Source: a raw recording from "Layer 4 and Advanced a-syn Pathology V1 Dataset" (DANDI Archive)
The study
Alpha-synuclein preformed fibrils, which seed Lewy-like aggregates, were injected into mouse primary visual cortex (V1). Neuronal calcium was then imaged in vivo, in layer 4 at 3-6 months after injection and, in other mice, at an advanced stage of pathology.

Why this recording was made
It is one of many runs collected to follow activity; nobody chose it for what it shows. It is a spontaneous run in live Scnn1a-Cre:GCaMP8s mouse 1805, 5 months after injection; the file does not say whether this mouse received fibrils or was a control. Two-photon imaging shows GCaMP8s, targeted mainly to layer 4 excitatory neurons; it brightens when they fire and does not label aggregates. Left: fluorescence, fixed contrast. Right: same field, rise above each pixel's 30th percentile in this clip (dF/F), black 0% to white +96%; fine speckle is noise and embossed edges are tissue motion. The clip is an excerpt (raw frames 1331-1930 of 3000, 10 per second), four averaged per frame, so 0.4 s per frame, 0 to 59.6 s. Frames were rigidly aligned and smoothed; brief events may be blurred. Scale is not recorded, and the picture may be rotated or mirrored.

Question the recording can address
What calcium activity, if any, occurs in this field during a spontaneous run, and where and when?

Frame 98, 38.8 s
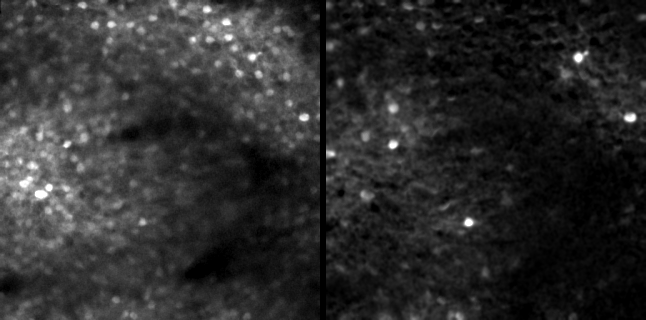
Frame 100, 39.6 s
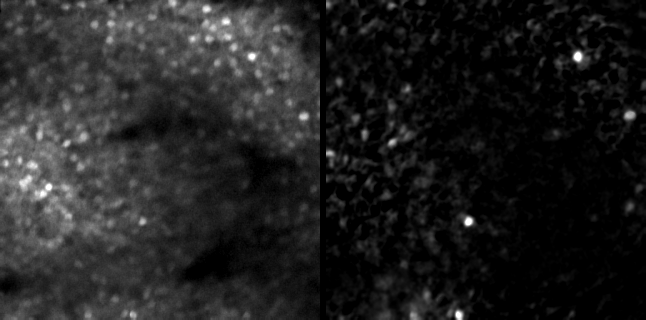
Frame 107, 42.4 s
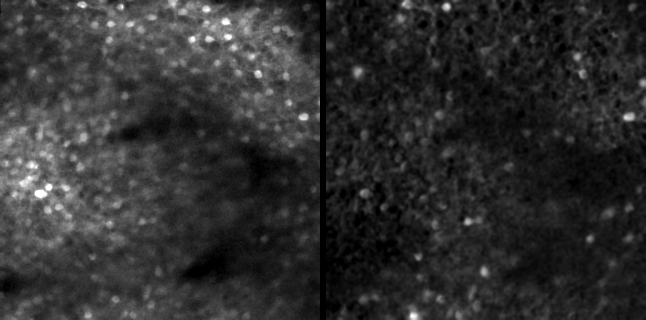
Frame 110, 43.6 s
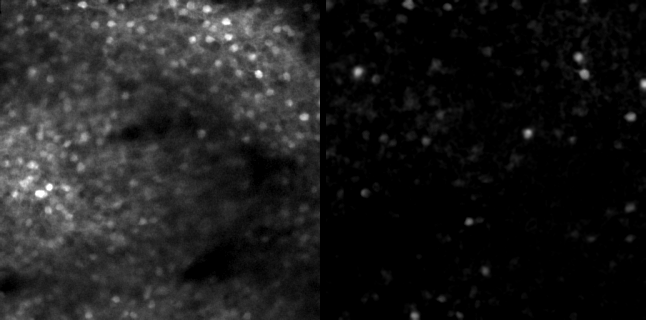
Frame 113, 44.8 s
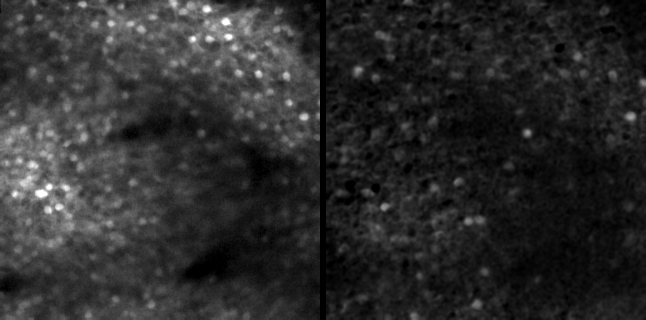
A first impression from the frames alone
The same adjacent upper-patch pair is engaged in three episodes, with dominance changing between them. The notes treat these as separate events, but by position the soma with a short process that is intense at 38.8-39.6 s is the one that surges at 50.0-50.4 s. The two somata that stay raised at 43.6 s occupy the same positions as this cell and its neighbour. In the first episode the upper member dominates, in the second both are moderately active, and in the third dominance passes from upper to lower, which stays raised to 58.8 s. Repeated joint use fits shared input or mutual coupling better than one chance handover, while changing dominance suggests fatigue of one cell or lateral competition. Both explanations are inference.

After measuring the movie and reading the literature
Neighbouring neurons overlap twice, not clearly linked
Two neighbouring brain cells in one mouse's visual cortex were raised together in two of three claimed episodes within a minute, an overlap no greater than shifted copies of their own traces often give, and tissue motion distorted one cell's signal.

The test this claim most needs, the full run at 10 Hz with depth correction, could not be run, nor could stimulation; cause is therefore untested. What follows concerns one pair in one minute.

The identity is right. The soma with a short process that surges at 38.8 s is the one that surges at 50.4 s, and its lower neighbour, 18 pixels away, is a distinct cell. They are not optical copies: profiles show two separate peaks, and at one moment the upper is brightest while the lower disappears.

The joint history is weaker than described: both are raised in 2 of 3 episodes and both start a new rise together in 1 of 3. In the first only the upper cell is active. In the second the lower fires while the upper sits on a plateau entered five seconds earlier. In the third the lower appears to start first (49.2 s), the upper follows (50.0 s), then the lower climbs on and stays raised. With 0.4 s frames this order is insecure. The lower plateau is clipped, but unclipped rim pixels confirm the crossover.

At 46.4-47.2 s the focal plane moved: many cells vanished, the upper became a bright disc, the lower fell below baseline. The upper cell's brightness tracks a plane index computed without the pair (r=0.63 before 38 s), so it probably lies mainly in an adjacent plane. That moment mimics competition. The rises at 38, 43 and 49-50 s occurred near the normal plane and are probably real calcium.

Is the co-activity special? Evidence is mixed. Overlap is not above circular shifts over the clip (18 against 8.9 frames, p=0.23) or in the late window (18 against 21.5, p=0.78), and 51 of 283 distant pairs with similar active time overlap as much. Against this, no other close pair overlaps as much (0 of 73), though 24 of 73 match it once active time is allowed for, and raw change correlation reached p=0.03 before common and motion signals were removed. Late-window correlation is slightly negative (-0.24, or -0.13 after plane correction), too weak and motion-affected to support competition. Overlap with a switch occurs in 5.4% of pairs here at any separation, and in close pairs of all four other movies opened (8 of 162).

Weak local similarity of V1 neighbours (PMC4974656), shared ongoing input in barrel cortex layer 4 (PMC5027246) and depth-motion artefacts (PMC7318612) are in print. No source paper was found and treatment is unknown. I rate this as ordinary overlapping activity; weak shared input remains possible.

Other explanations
1. Shared input or a common local ensemble: about 20%. For: highest overlap of the close pairs, episode 3 in-plane (plane index 0.14 or less), starts within 0.8 s, raw change correlation p=0.03. Against: B flat in A's first surge, A flat in B's earlier rises, no excess over shifts, 51 of 283 distant matched pairs overlap as much.

2. Mutual coupling, fatigue or lateral competition: about 4%. For: correlation inside the late window is negative (r -0.24; -0.13 after plane-index regression), and the slow trace of B lags A (correlation rises from 0.42 at zero to 0.60 at 3.2 s). Against: the negative value includes the focal excursion and weakens after correction, the lag is dominated by one long B plateau, B starts before A in episode 3, and A does not fall when B rises in episode 2. No test here addresses inhibition or fatigue.

3. Optical spill: about 2%. Line profiles show two peaks with a low trough; at frame 119 A is maximal while B is strongly negative.

4. Focal shift as sole cause: about 2%. It accounts for most of the contrast at frames 117-119 and may inflate frame 100 (index 0.43) and frame 68 (0.74); the rises at frames 96-99, 107-110 and 124-133 lie at 0.15 or less. Frame 123, just before episode 3, is still at 0.37.

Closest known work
Nearest: PMC4974656 (passages opened). Tuning similarity of mouse V1 pyramidal cells falls with distance, length constant about 38 um. Same: nearby V1 excitatory cells are weakly alike. Differs: stimulus tuning, population statistics; no spontaneous pair events. Left as new: nothing established; only an anecdotal pair with a switch of brightness.

PMC5027246 (passages opened): nearby layer 4 cells in barrel cortex share ongoing synaptic input (CC about 0.5), not inherited from thalamus. Differs: intracellular pairs under anaesthesia, barrel cortex.

PMC8643497 (passages opened): fibril-seeded mice, S1 layer 2/3; pairwise correlations raised in whisking, not when stationary. Same: fibril model, circular-shift null. Differs: area, layer, no neighbour-pair analysis.

PMC7318612 (passages opened): axial motion distorts activity-running correlations in awake mouse V1 imaging. Same kind of artefact as at 47.2 s; differs: synaptic GCaMP, reference volume.

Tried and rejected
- Optical spill: rejected. 
- Lateral drift: whole-patch residual 0.4 px at most. 
- Neuropil: order unchanged for coefficients 0, 0.5, 0.7, 1.0. 
- Display clipping: real for B; crossover checked in unsaturated rim pixels, peak height not recoverable. 
- Frame 119 as a further A event: not counted; A was probably still raised, but its height is mostly a plane change. 
- Automatic onset test: 0 of 2 A onsets (frames 96, 126) near a B onset (86, 107, 121; also 48), p=1.00. Not relied on: the frame 121 call follows the focal excursion and hides the frame 124 rise. 
- Processing: the excerpt is 60 of 300 s, which makes any overlap anecdotal; baselines are percentiles of the clip; 0.4 s averaging makes order within a frame or two insecure; single-plane imaging made the false contrast at 47.2 s. None of these plausibly creates the in-plane rises themselves. 
- Positive check: the extraction recovers the visible A and B surges.

